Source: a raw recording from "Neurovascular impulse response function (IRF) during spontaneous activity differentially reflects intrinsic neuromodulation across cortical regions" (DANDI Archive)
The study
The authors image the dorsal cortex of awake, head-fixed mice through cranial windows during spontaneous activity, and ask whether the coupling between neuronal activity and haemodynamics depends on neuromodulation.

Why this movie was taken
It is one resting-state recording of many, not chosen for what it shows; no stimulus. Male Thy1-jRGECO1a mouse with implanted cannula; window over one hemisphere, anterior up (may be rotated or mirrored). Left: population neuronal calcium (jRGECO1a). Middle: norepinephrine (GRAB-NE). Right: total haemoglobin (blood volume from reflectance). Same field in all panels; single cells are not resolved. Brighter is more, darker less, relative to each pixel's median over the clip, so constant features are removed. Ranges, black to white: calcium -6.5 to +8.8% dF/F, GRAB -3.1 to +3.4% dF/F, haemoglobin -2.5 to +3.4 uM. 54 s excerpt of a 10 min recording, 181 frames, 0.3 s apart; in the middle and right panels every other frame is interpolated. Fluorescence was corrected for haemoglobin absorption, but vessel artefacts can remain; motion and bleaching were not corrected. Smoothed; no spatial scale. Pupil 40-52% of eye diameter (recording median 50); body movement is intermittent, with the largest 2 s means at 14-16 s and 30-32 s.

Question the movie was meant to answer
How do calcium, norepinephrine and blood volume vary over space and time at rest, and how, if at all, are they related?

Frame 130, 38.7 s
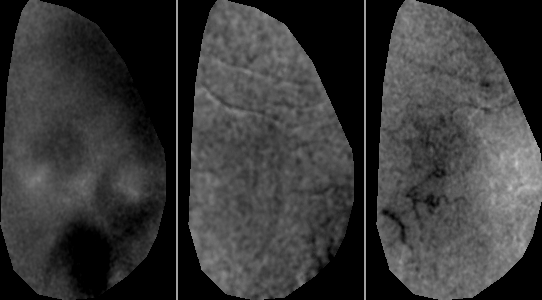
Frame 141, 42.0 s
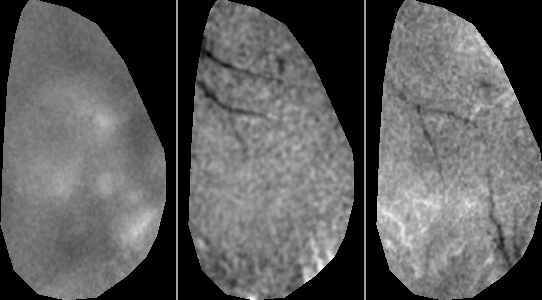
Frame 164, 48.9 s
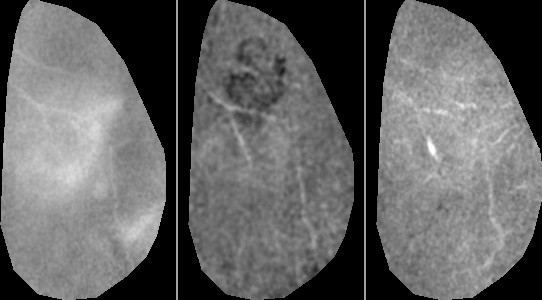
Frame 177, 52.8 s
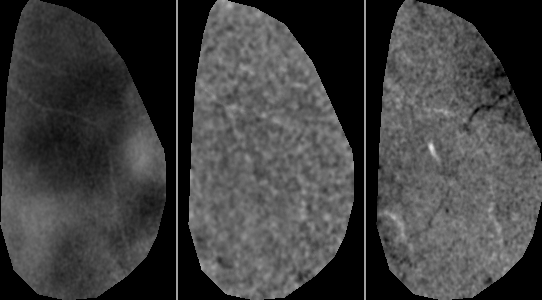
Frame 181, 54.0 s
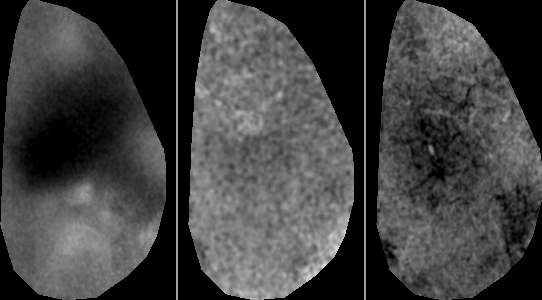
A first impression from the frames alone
Neurons switch silence and activity as whole, sharply bounded modules, and the same flank module shows both extremes. Seen: the flank forms a dark oval at 24.0, 33.9, 35.4 and 39.9 s, yet a similar territory is the most active at 46.2 and 50.7 s. A compact posterior oval is silent at 38.4-38.7 s. A round central territory is bright at 44.7 s and dim as a small disc at 38.7-39.9 s; a larger oval there is black at 54.0 s. Edges are surprisingly sharp for smoothed wide-field calcium. Inference: regional down states during quiet wakefulness that respect cortical areas or thalamic input modules. Down states are known from sleep and quiet rest; local whole-module silence next to active neighbours would be worth documenting.

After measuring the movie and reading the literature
Cortical patches dim one at a time
In a quietly awake mouse, patches of cortex about the size of sensory areas briefly dim while neighbours stay active, but the dimming is graded, soft-edged, mostly what ordinary correlated fluctuation would produce, and not shown to be silence.

What failed first. Silence could not be tested: the movie shows change from each pixel's median, with no spike recording or absolute level. The tests that could be run mostly went against 'sharply bounded modules switching as wholes'. Dark edges are mostly 17-39 pixels wide in a 300-pixel field, like bright ones. In the flank, frames in which the territory is partly dark outnumber wholly dark ones, 46 to 20, and the darkest frames are not consistently more uniform, as a floor would predict. Dark outlines recur more than randomly displaced ones, but no more than in surrogates that keep the spatial covariance (2.06 against 1.89-2.36; second recording 2.32 against 1.95-2.45). Recurrence therefore needs no fixed border.

What is there. Compact calcium patches dim for a fraction of a second to about two seconds while neighbours stay bright. The flank is low at 4 of 4 listed dark times and high at 2 of 2 bright ones; the posterior oval is low at 2 of 2. The central disc is deeply low at 54.0 s, but at 44.7 s it only stands out from its surround. Dark territories match those of a second recording of this mouse (0.81, displaced maximum 0.69) and, barely, this movie's bright ones (0.71 against 0.69). Local dark patches also appear in two other mice, roughly mirrored across hemispheres.

Cause. In the main movie, haemoglobin inside dark patches bottoms 0.9 s later, and calcium and haemoglobin maps agree at that delay, not at zero. That favours neuronal signal, though two named frames do not follow it and haemoglobin is already somewhat low beforehand. Barrel, visual and limb cortex are inferred from position; thalamic input and reduced firing are untested.

Results left unexplained. The flank has fewer partly dark frames than surrogates (46 against 51-72), but not in the second recording. The posterior territory has 9 frames below two standard deviations (surrogates 1-8), but 1 in the second recording. Two-component fits are favoured there and in the central disc, which heavy tails alone could cause. Bright outlines recur less than surrogates.

Conclusion. Graded, area-scale spontaneous fluctuation is about 85% likely; true local down states about 10%. Local activation and deactivation in quiet wakefulness is already reviewed (PMC6331430), and area-shaped spontaneous events and calcium domains are published (PMC7026117; PMC10174627). The dataset abstract does not mention this; its paper was not found. Nothing conceptual remains as new.

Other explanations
1. True local down states, about 10%. For: dips of 4-6% can arise in one 0.3 s step, last under 2.4 s, posterior onsets (n=6) follow mild activation, posterior has 9 frames below -2 SD against surrogate 1-8. Against: no floor, no excess of whole-module dark frames, depth not beyond surrogate, posterior tail absent in the second recording; no electrophysiology. 
2. Haemodynamic or correction artefact, about 3%. For: vessel residue is visible. Against: fast onset, non-vascular outlines, Hb lag. 
3. Motion, illumination or display, under 2%. Against: opposite signs in neighbouring territories, recurrence across sessions, little clipping. 
Contributor rather than rival: uneven indicator expression may shape dF/F amplitude and outlines; it cannot alone give opposite signs at once.

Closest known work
Nearest: PMC6331430 (opened; review): same - in awake rodents cortical activation or deactivation can occur locally, especially in quiet wakefulness, V1 and S1 in different states; differs - multisite LFP, no images of outlines. What is left as new: only a picture of it in calcium, nothing conceptual. 
PMC7026117 (opened): spontaneous limb- and barrel-shaped depolarisations, frequency compared with quiet wakefulness; differs - voltage dye, depolarising phase. PMC10174627 (opened): reproducible calcium domains within areas; differs - not sign-resolved. PMC9876570 (opened): widefield deactivation in awake mice; differs - ripple-triggered, strongest in retrosplenial cortex. PMC6510533 (opened): bilateral ongoing fluctuations; differs - no local silences. PMC5328594 (opened): area-shaped spontaneous motifs, long depression epochs for thalamic units; differs - spike-triggered averages. PMC7179949 (opened): localised factorisation, method only. PMC12632314, PMC4686423 (abstracts only): induced local ON/OFF or slow waves, not spontaneous.

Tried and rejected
Fixed borders beyond covariance (surrogate, a check: not supported). All-or-none switching (not supported; one unrepeated flank hint for it). Silence floor (none). Sharp edges (ordinary). Haemoglobin artefact (unlikely). My earlier displaced-edge null was too weak: it tests only for any spatial structure. Dark and bright edge maps correlate at 0.44 (0.35 in second recording). Not runnable: electrophysiology, sensory mapping, whole 10 min recording. Not run: surrogates in the two other mice. Last literature search refused at the limit. Processing: median subtraction removes absolute level, so silence cannot be read; 0.8-1.5 px smoothing is far narrower than 17-39 px edges and cannot create the patches; calcium is every third 10 Hz frame, so events are undersampled; a 54 s excerpt gives few events.

